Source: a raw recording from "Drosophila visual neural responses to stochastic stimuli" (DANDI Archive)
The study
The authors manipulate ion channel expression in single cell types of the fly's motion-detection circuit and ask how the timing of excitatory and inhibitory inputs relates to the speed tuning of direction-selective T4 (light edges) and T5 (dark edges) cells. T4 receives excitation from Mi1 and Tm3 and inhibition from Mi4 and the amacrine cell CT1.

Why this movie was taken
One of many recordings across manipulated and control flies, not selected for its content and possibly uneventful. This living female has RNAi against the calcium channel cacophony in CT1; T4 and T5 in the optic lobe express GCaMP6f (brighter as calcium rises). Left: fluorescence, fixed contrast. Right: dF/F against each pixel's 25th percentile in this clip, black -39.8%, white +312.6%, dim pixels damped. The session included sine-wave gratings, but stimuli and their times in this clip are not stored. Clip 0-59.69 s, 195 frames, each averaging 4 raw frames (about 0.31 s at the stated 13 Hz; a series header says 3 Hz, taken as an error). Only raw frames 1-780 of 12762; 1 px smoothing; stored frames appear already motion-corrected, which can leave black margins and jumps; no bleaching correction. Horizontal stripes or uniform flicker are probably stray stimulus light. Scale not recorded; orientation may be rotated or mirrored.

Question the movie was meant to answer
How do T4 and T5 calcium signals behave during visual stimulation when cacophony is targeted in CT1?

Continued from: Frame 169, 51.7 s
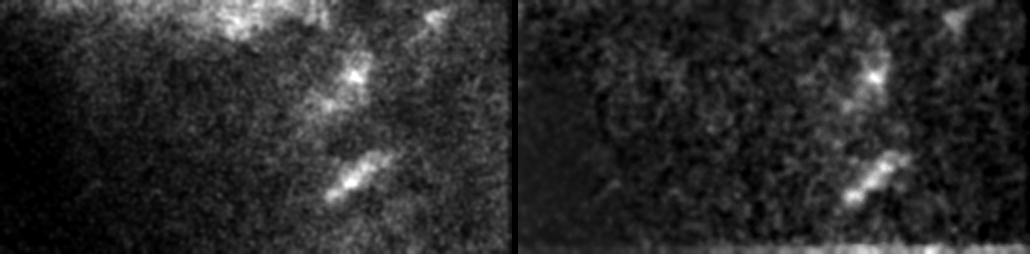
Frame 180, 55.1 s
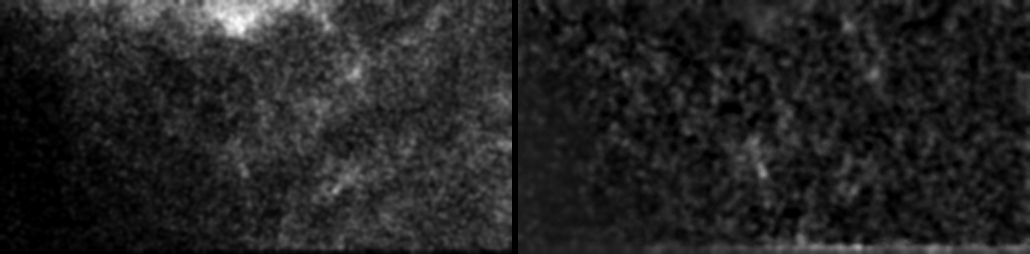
The T4/T5 neurites of the border and central groups reach peak calcium together and then recover almost together, as if a drive they share had ended. At 52.3 s the border process is at its brightest and broadest, with a bent tip, and the central row is a curved, multi-part cluster. Both are still strong at 52.9 s but have lost most of their dF/F by 53.5 s. The border group is near background by 53.8 s, while a central spot lingers weakly to 54.5 s. The upper site fades first, mostly gone by 52.9 s.

Faint fluorescence remains at both sites at 55.1 s and the bright patch persists, so calcium clearance explains the fall better than loss of focus. Activity lasting about three seconds in place suggests repeated or slow-moving drive rather than one quick edge, though bursting is possible. A weak spot toward the dim region at 55.1 s may be a new response, but one frame cannot establish a sweep. The recovery shows that excitation still terminates; it does not isolate CT1's inhibition.

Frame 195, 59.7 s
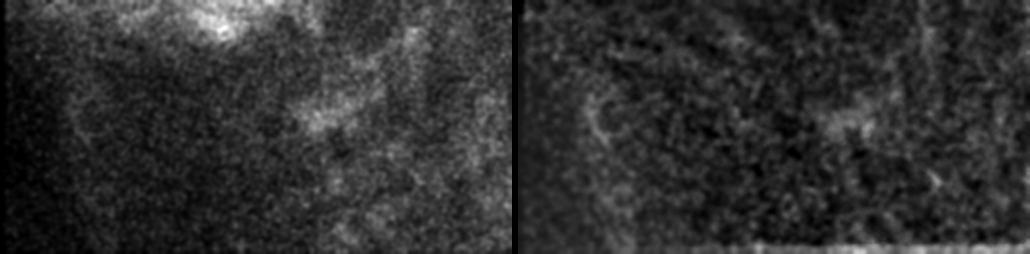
T4/T5 border and central groups flash once more, the population rests for about two seconds, and then a new round of activity begins. The dim-side spot at 55.1 s is gone by 56.0 s without starting a sweep. At 55.7 s the central and border sites brighten together in one frame, well below their 52.3 s peak, and fade by 56.6 s. dF/F then stays near noise until 58.2 s.

From about 57.5 s the leaked background climbs again. By 58.8-59.1 s the central patch is raised with a faint extension toward the upper site, and at 59.7 s it persists as an oblique row. A thin arc also appears deep in the dim region at 59.7 s. The same pair, a central group followed by outer dim-region processes, opened the 11 s sweep at the same phase of brightening, so another light edge is probably entering from that side. The bright patch has shifted and the lower margin widened, so movement may add to both signals.

Over the minute, local and repeatedly sweeping responses rose and recovered with cacophony targeted in CT1, as they also do in control flies. Without exact stimulus records and identified cells, altered inhibition or speed tuning cannot be judged.

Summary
T4 and T5 neurons compare excitation and inhibition arriving from neighbouring visual columns, so a moving edge should activate them in sequence. GCaMP6f shows their calcium; CT1's output is not visible. A uniform background, probably leaked display light, rises and falls over about 24 s, crossing half-way up at 11.4 and 35.1 s and half-way down at 24.0 and 47.7 s. A front of T4/T5 calcium accompanies each crossing. The first two (11.1-12.9 and 23.1-25.5 s) run from the dim region to the border of the brighter neuropil; the next two (34.2-36.3 and 46.8-48.3 s) run the other way. The clip opens with a brief, widespread rise, strongest at one site (0.3 s). Far-edge neurites respond at 14.2-16.3 s. Border, central and upper groups are active after darkening (25.5-28.3 and 49.5-53 s), and a cluster beside the bright patch is active in the second bright phase (36.6-43.7 s). A new round starts as the background rises again (59.7 s).

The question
Partly. With cacophony targeted in CT1, T4/T5 calcium still follows moving brightening and darkening as brief fronts across neighbouring neurites, then recovers. The best evidence is the four sweeps and their match to the leaked light. Three control flies and two more knockdown flies show fronts near the same times, and mostly the same reversal, so a shared visual stimulus is far likelier than spontaneous firing. From other work, T4 answers brightening and T5 darkening [PMC5582866]; which cells respond here is inferred. No sustained, field-wide activation appears. The movie does not show whether the knockdown worked or changed inhibition, direction selectivity or speed tuning. That needs exact stimulus logs, identified T4/T5 layers and matched statistics across flies.

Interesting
1. Sweep direction reverses between the first and second light cycles, with brightening and darkening fronts agreeing within each cycle. The reversal is nearly certain and also appears in controls, so a reversed stimulus acting on intermingled opposite-preferring cells explains it without weakened null-direction suppression. Test suppression in layer-identified axons, with and without the knockdown.

2. The far upper site and border group are active together as the background reaches its low level (25.5 and 49.5-53 s), after sweeps in opposite directions. They may be T5-rich sites driven by darkening. Confidence is low to moderate with two cycles, although both also rose at 0.3 s. Test with isolated light and dark edges over the full recording and cell-type-specific labelling.

3. The bright patch stays strongly fluorescent but shows little dF/F. Dense labelling is likelier than raised resting calcium, with moderate confidence; sustained activity would also raise its own baseline and hide in dF/F. Test with a calcium-independent red marker, anatomical registration and lifetime imaging of a suitable calcium sensor.

